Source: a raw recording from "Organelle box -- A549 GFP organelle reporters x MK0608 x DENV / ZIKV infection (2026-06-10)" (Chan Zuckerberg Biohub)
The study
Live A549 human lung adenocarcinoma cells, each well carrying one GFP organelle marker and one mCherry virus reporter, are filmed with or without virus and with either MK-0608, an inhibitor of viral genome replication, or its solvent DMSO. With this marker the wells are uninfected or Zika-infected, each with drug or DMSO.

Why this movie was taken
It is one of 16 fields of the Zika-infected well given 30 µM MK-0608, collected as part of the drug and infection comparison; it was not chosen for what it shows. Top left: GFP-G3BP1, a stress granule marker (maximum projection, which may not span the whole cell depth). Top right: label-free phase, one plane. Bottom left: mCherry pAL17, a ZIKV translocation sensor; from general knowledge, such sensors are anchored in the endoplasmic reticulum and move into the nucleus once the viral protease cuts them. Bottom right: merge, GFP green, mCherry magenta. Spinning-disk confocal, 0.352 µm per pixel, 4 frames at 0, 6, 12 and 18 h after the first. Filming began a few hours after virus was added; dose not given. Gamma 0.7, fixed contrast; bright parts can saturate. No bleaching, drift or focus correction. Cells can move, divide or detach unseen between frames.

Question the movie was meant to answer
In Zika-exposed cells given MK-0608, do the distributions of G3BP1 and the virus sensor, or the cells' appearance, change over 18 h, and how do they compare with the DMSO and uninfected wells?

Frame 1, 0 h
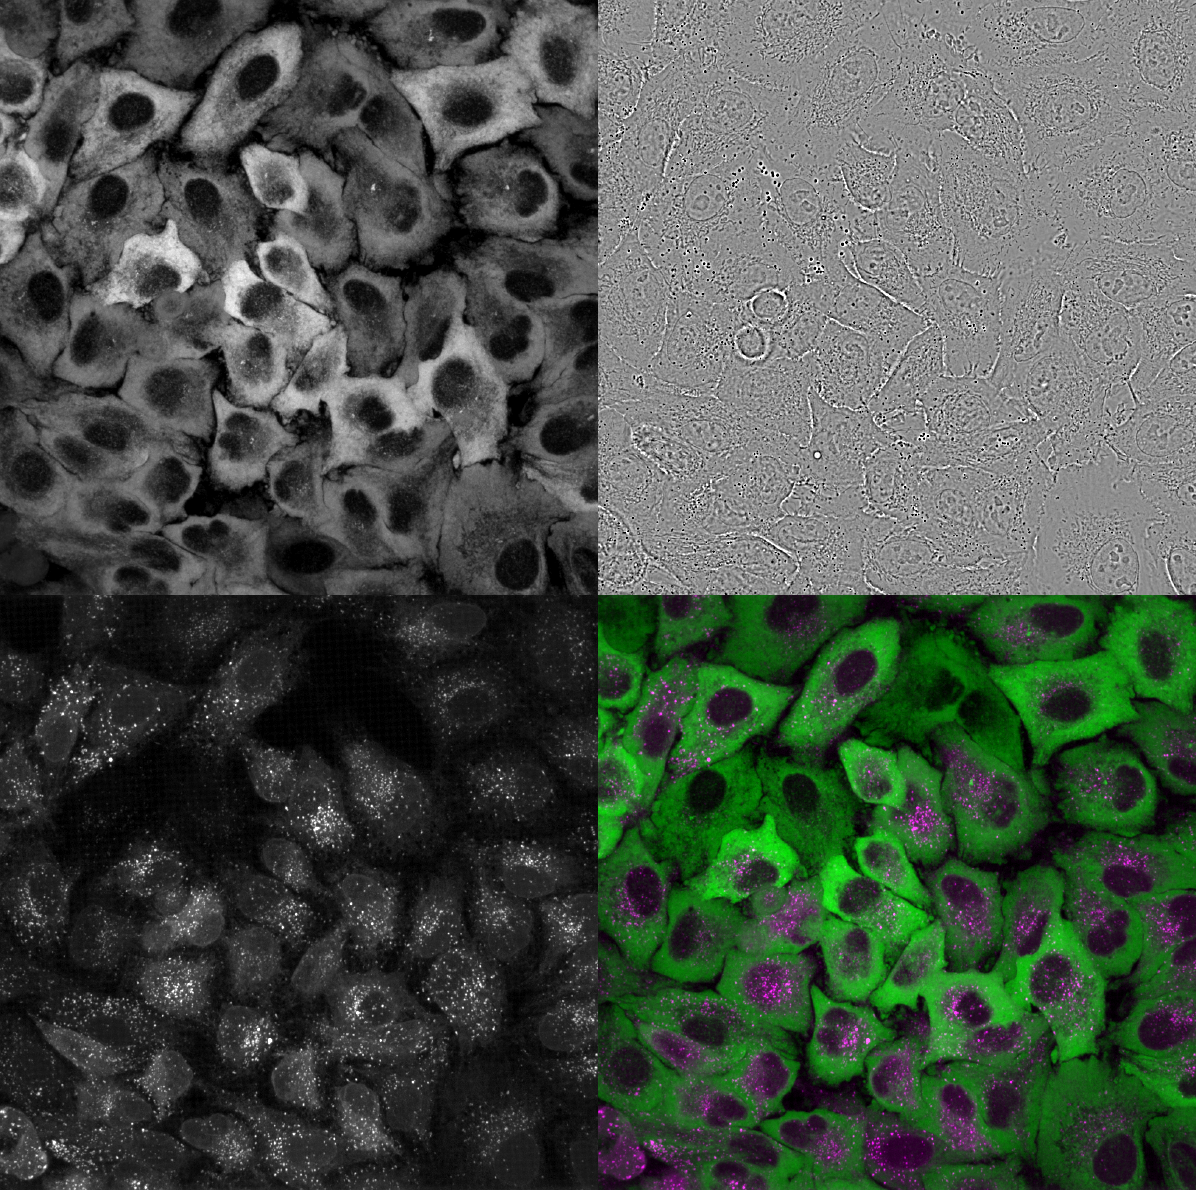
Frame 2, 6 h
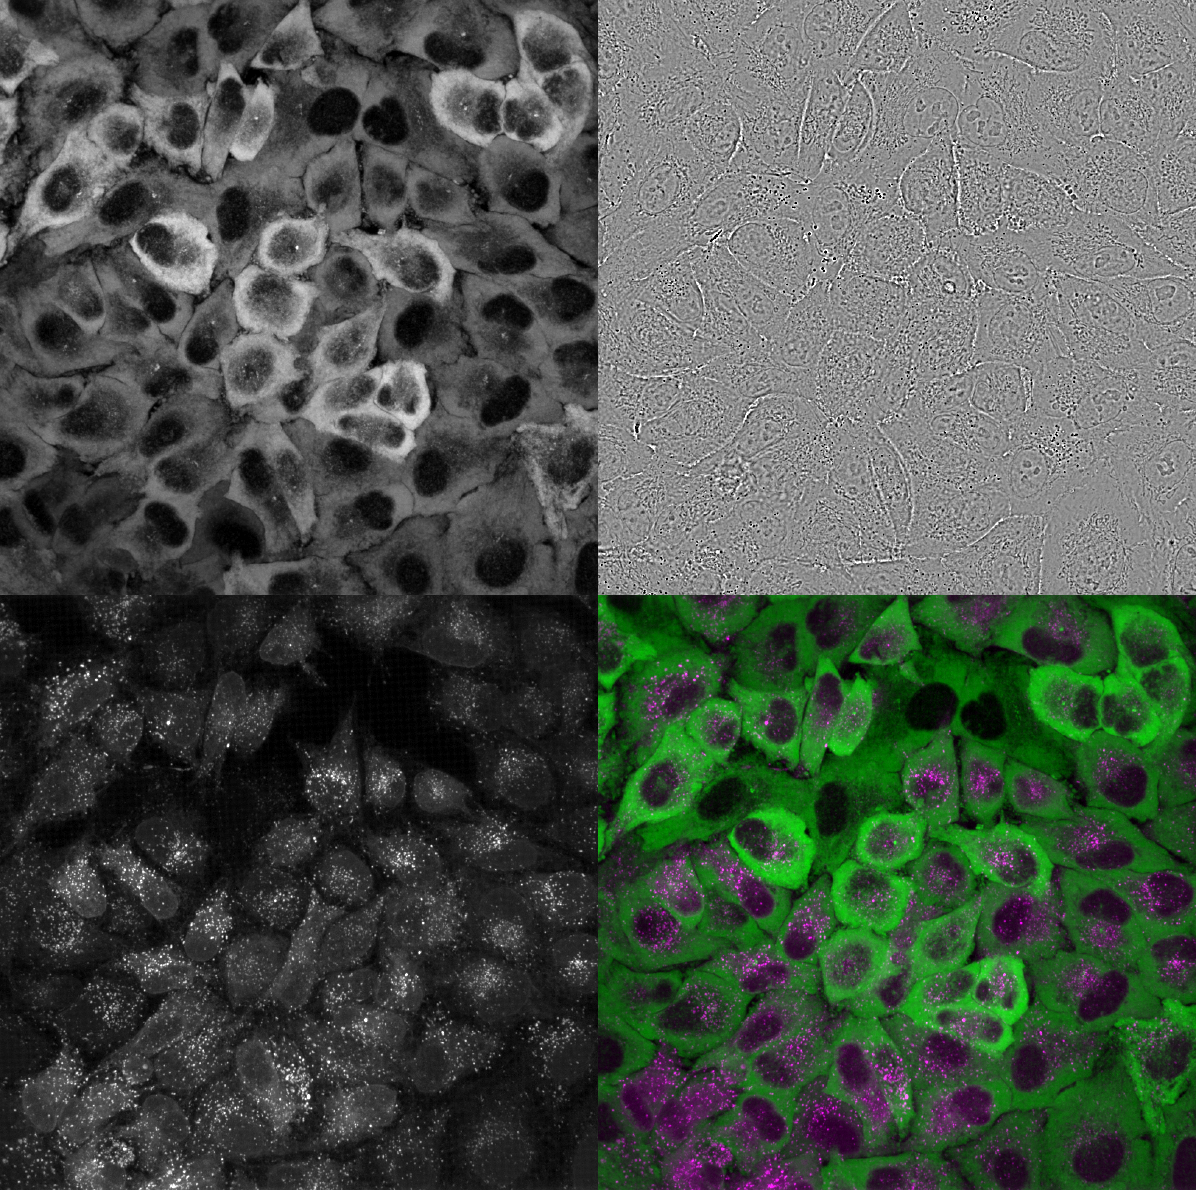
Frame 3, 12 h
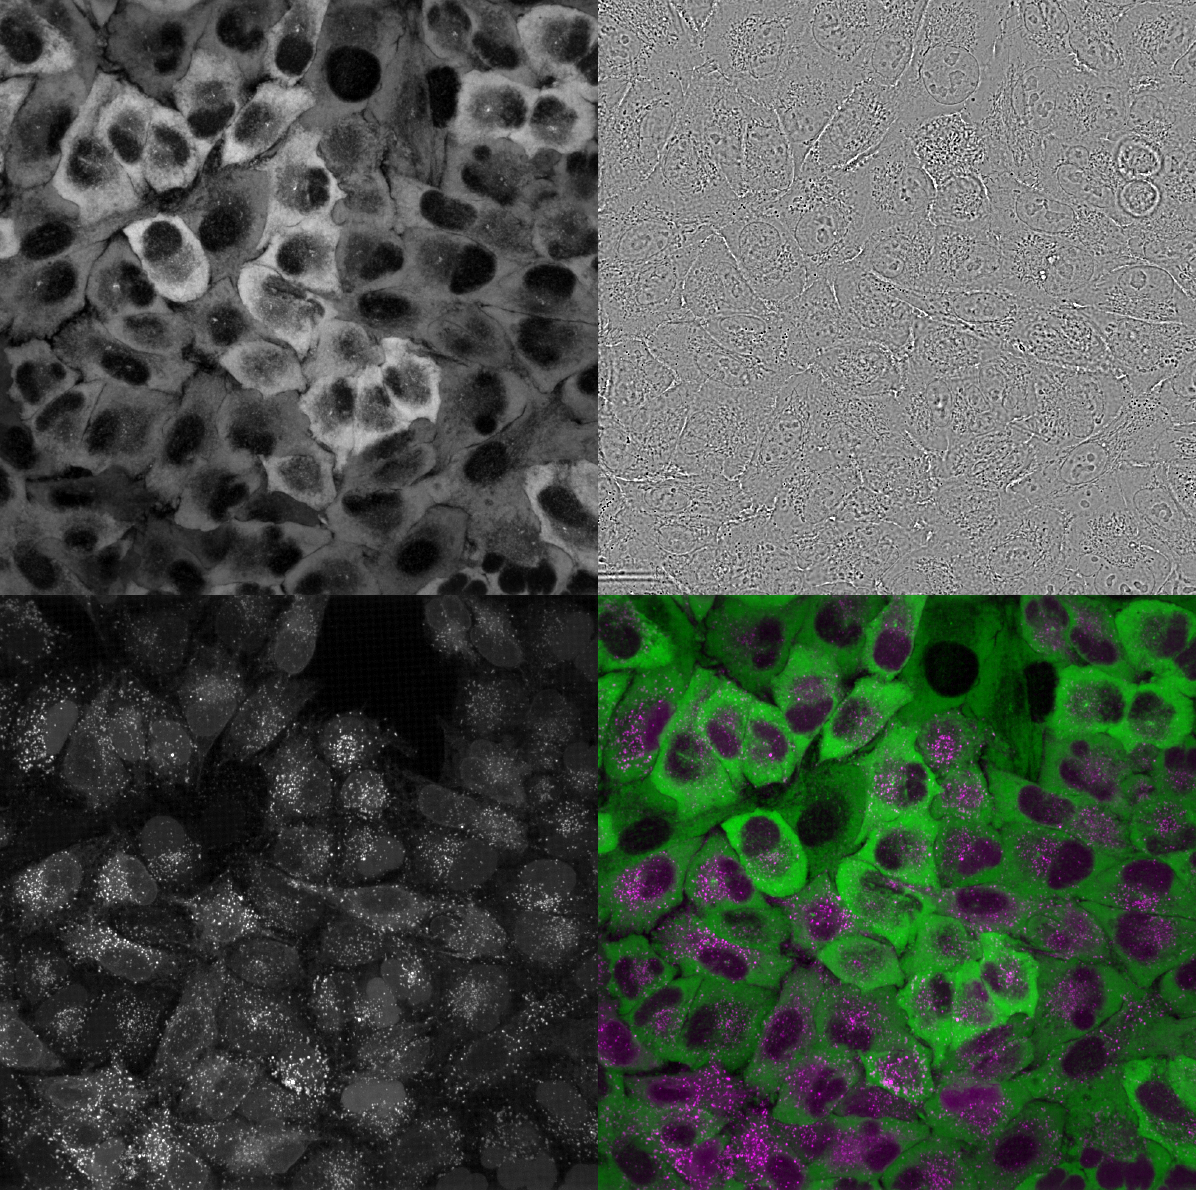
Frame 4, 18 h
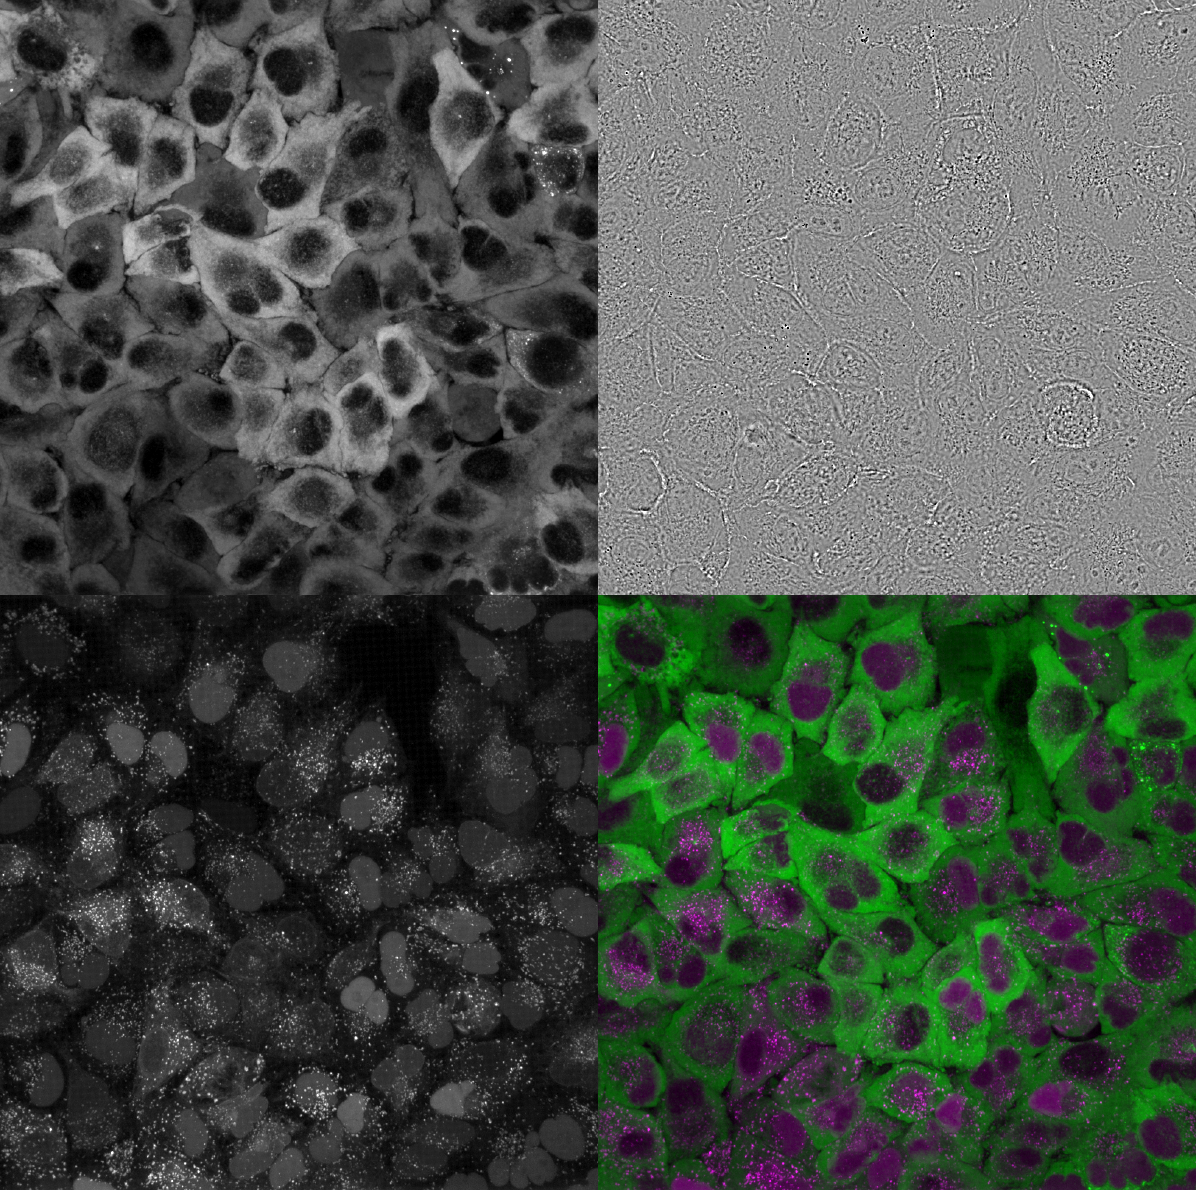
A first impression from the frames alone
Numerous G3BP1 foci in only a few cells, while many cells with filled nuclei have none. Frames: at 18 h a few cells carry many bright G3BP1 foci. The two clearest have sensor-filled nuclei and one has dim diffuse G3BP1, whereas most cells with filled nuclei keep diffuse G3BP1. The same foci are common in the infected DMSO well and do not develop without virus. Established: Zika is known to restrain stress granules. Inference: protease activity may come first and foci may form only above a higher viral load or after a failure of that restraint, so the drug exposes two separate steps. The dim diffuse pool suggests G3BP1 moved into foci or was lost, and the foci could be aggregates, virus-associated bodies or stress granules.

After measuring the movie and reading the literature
Few sensor-positive Zika cells show G3BP1 dots
In one drug-treated Zika field at 18 h, about 49 of 52 cells scored with virus-sensor signal in the nucleus had no cluster of G3BP1 dots and a few cells had vivid ones; such dots are commoner in infected cells without drug and nearly absent without virus, but which comes first in a given cell was not tested.

The tests this idea needs - order within tracked cells, viral load, and identity of the foci - cannot be run on four frames six hours apart, and some counts go against it. What remains is descriptive.

At 18 h the main field has two vivid cells with many G3BP1 foci and a few with fainter granules, among neighbours with sensor-filled nuclei and diffuse G3BP1. By automated scoring 49 of 52 filled cells lack foci. The field's own foci-cell count is 1, 4, 0, 4, so the number alone shows no rise; the two clear cells rest on viewing.

The controls support a link with infection. Two uninfected fields have 0-1 foci cells per frame. The infected DMSO field goes 0, 5, 27, 30. At 18 h three drug fields have 4/115, 0/109 and 21/117. Thus the response is uneven within one well, and the drug does not reliably abolish it.

Filled cells without foci are also the rule in DMSO at 6 h (36 of 37), so the drug does not create that state; a slower programme is the simpler reading, inferred from one well per condition. Widespread foci follow widespread filling at population level. But of the five earliest DMSO foci cells only one was scored filled, and the association is absent at 18 h in DMSO (p=0.79), in D6_12 (p=0.31) and in the main field (p=0.36). It appears in DMSO at 12 h (25/77 v 1/26, p=0.003) and pooled drug fields (p=0.03). Sensor-first is therefore unproven.

A load threshold is also untested: sensor brightness mostly fails to predict foci among filled cells, although foci cells are brighter in DMSO at 18 h. Depletion of a dim pool is not general, since foci hold about 5-6% of perinuclear signal and foci cells are usually not dimmer; DMSO at 18 h is the exception. Two sensor-null cells form foci, excluding bleed-through as a general cause.

Could processing have produced it? Maximum projection can place foci of one overlapping cell over another, hide foci outside the imaged depth, and misassign foci to nuclei; lobed nuclei are split or merged. This could create or erase modest filled/unfilled differences. Reduced size and gamma limit focus sizing. It cannot easily produce vivid foci confined to whole cells beside foci-free neighbours, or the uninfected/infected contrast.

Zika restraint of stress granules with foci in about 10% of cells is known, as are RNase L-dependent G3BP1 bodies in A549 and protease sensors. New here is only their descriptive pairing in living cells with MK-0608.

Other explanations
1. Drug exposes a new uncoupling: about 10%. The same state exists in DMSO. Foci share among filled cells is lower in drug at 18 h (15/132) than DMSO at 12 h (25/77), but drug fields range from 0/32 to 12/48.
2. Viral-load threshold: about 30%, untested. Sensor gives no support: filled cells with/without foci have medians 0.095/0.106 (drug 18 h); DMSO foci rates by ratio 0-2, 2-3, 3-5, 5-8, 8-15, >15 are 7/83, 2/45, 14/62, 16/49, 13/45, 3/17. In favour: in DMSO at 18 h foci cells are sensor-brighter (0.164 v 0.109), and drug rates rise 9/447, 6/196, 9/136, 4/48, 3/19, 0/2. Sensor level depends on reporter expression.
3. RNase L-dependent bodies: about 35% for the round-foci cells, on morphology only. Fine granules and large DMSO aggregates do not fit.
4. Dim pool from condensation or loss: untested by tracking. Against: foci cells not dimmer overall in drug (0.251 v 0.215) or D6_12 (p=0.92), brighter in DMSO at 12 h (p=0.046); foci hold about 5-6% of signal. For: dimmer in DMSO at 18 h (p=0.028, 13% in foci), and hand-placed points in one sensor-null foci cell fell from about 0.23 to 0.13-0.18 while two foci-free neighbours stayed near level; points were too scattered to rely on.
5. mCherry bleed-through: excluded as a general cause by two vivid sensor-null foci cells. Their own infection is unknown.
6. Projection, focus or segmentation: see full report.
7. Foci before or independent of protease activity: not excluded (1 of 5 early DMSO foci cells filled).

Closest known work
Nearest opened: PMC6613768 (passages): Zika blocks arsenite stress granules; about 10% of infected cells have foci (TIA-1, fixed). Same: minority of infected cells with foci. Differs: no live G3BP1, inhibitor or protease sensor. What is left as new is only the descriptive pairing of G3BP1 foci with a protease sensor in living A549 cells with and without MK-0608. PMC7008361 (passages): small spherical G3BP1-positive RNase L-dependent bodies in A549, distinct from stress granules; poly(I:C), not Zika. PMC9640912 (passages): ER-anchored protease sensor entering the nucleus from about 8 h of dengue infection; no G3BP1. PMC10830107 (abstract only): Zika RNA is prone to G3BP1-dependent condensation, which the virus counters. PMC8177694 (opened, my search words had no match; abstract): variable RNase L effects in single cells with dengue.

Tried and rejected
Raw low-threshold spot counts: dominated by texture and the perinuclear spot. Tracking across 6 h: not reliable. Nuclear/cytoplasmic GFP, foci v non-foci: higher in D6_12 18 h (0.21 v 0.12, p=0.007), C6_10 12 h (0.26 v 0.15, p=0.0007) and 18 h (0.21 v 0.12, p=0.011), but lower in C6_10 6 h (0.07 v 0.15, p=0.018, 3 cells) and no difference in the main field (p=0.64); confounded by shape, not used. Texture: p=0.11, 0.38, 0.32, 0.87, and 0.003 in C6_10 18 h. Folders other2 and other9 were on disk, not opened by me, identity unverified, kept out: on the looser >=5 count other2 gave 1, 4, 2, 0 cells and other9 2, 9, 37, 38. Tests needed but not runnable here: short-interval filming, eIF3, poly(A), dsRNA, phospho-eIF2alpha, RNase L knockout, cycloheximide.

